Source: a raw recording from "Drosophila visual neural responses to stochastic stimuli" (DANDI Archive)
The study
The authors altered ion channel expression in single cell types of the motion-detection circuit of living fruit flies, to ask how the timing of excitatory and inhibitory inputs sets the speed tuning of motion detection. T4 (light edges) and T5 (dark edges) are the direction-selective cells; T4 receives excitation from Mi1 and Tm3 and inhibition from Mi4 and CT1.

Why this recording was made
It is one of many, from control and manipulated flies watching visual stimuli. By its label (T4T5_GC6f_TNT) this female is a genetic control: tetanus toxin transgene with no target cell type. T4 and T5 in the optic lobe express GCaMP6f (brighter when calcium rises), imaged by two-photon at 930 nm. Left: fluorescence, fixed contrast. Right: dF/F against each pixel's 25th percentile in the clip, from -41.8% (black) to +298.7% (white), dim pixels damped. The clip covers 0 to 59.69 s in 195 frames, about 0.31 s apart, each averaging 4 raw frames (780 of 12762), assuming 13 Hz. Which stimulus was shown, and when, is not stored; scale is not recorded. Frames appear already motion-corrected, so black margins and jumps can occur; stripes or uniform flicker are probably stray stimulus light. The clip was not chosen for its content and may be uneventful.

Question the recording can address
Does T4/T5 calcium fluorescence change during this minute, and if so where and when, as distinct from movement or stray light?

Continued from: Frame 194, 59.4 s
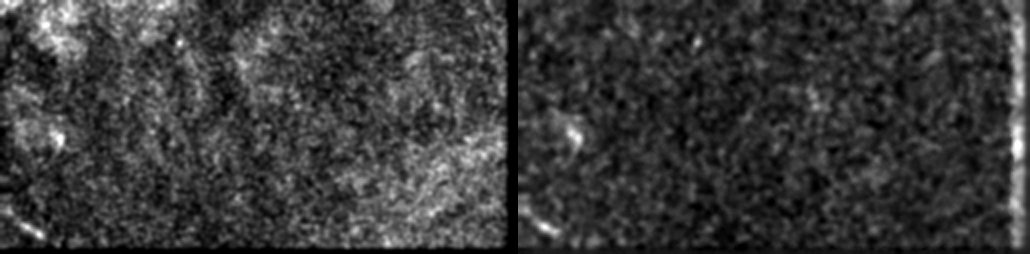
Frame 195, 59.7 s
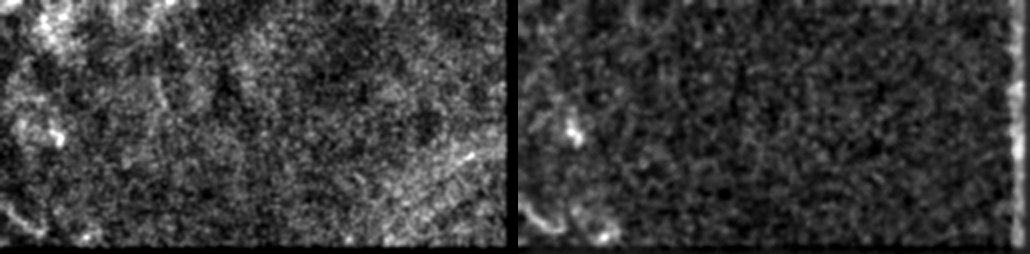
The T4/T5 processes far from the striated bundle stay lit as the clip ends, and a third site joins them. The swelling keeps its dF/F and now shows two joined lobes with a short extension, suggesting adjacent varicosities on one neurite. The corner neurite loses its bright end but shows more of its length as a hook. Beside it, a spot with a diffuse halo brightens at the field's edge, in raw fluorescence and dF/F.

Calcium entry spreading to neighbouring retinotopic positions could explain this, and the swelling's persistence makes a single-frame fluctuation unlikely. However, the bundle's strands sharpen clearly and a thin central process appears with almost no dF/F, so the focal plane is probably changing too. The hook's altered shape fits refocusing best.

With no later frames, decay cannot be tested. Across the minute, brief, local calcium transients are likely, best supported by the travelling sequences and by their return to the same sites after 24.3 or 12.3 s. That timing points to a repeated visual stimulus, which the file does not identify.

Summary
T4 and T5 compute motion direction from excitatory and inhibitory inputs offset in space and time, and GCaMP6f reports the resulting calcium. In this control, transmitter release should be intact.

The processes rested for most of the minute, between brief, local and ordered signals on two paths. On the first, activity starts at one edge of the field, passes beside the striated bundle and reaches the opposite edge: at 7.7-8.6 s, again at about 32.0-33.2 s, and weakly at 56.6 s onward. On the second it moves away from the bundle: at 34.8-35.7 s, ending in a cluster of swellings, and at 47.1-48.0 s, ending in an elongated body that saturated the dF/F scale by 47.7 s and faded in place. Groups also lit at 11.1-11.4 s, 25.8 s, 28.9-31.7 s and 52.3-54.8 s, and new sites at 59.4-59.7 s. From 38 to 46 s nothing rose. No layer-wide response appeared.

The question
Yes, very probably: T4/T5 calcium changes briefly and locally, and is probably driven by a repeated stimulus. Sites return at fixed intervals: the cluster beside the bundle lit at 8.0, 32.3 and 56.6 s, 24.3 s apart, and the second path repeated after 12.3 s. No other interval recurs comparably. In another control fly, activity also peaks at 7.7-8.9 and 32.3-34.5 s and is absent from about 38.5 to 46 s; a third repeats after about 25 s, and a control with an unmanipulated Mi1 driver after about 12 s. Activity does not follow the brain's movement in this clip, and the signals travel much farther than the brain shifts. Compact, patchy form argues against stray light. Depth changes still add to some signals, since the bundle is slightly sharper when activity is high; the signals at 0.3-0.6 s and the corner neurite at 59.4-59.7 s may be mostly refocusing. The bright margin lines are displaced tissue. Which stimulus was shown, and whether T4, T5 or a given layer responded, cannot be told.

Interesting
1. Two paths recur, one past the bundle and one away from it. T4/T5 are retinotopic (PMC8769539), so these could be edges moving in different directions through different subtypes. I am confident of the repeats and moderately sure of moving edges. Mapping receptive fields, then presenting edges in opposite directions with logged timing, would test it.

2. The same place answered with different strength: the second path ended in modest swellings at 35.7 s but a saturated body at 47.7-48.0 s. Different cells or edge polarities may be driven, or focus may differ. Confidence is low to moderate. Sparse labelling with a calcium-insensitive second fluorophore and volumetric imaging would separate these.

3. Some transients began as the brain shifted, although other shifts produced none. A stimulus could make the fly move as well as drive T4/T5, and locomotion can enhance responses of fly motion-sensitive neurons (PMC4443275). Confidence is low, since behaviour is not shown. Filming the legs while imaging, with depth control and a dark screen, would test it.

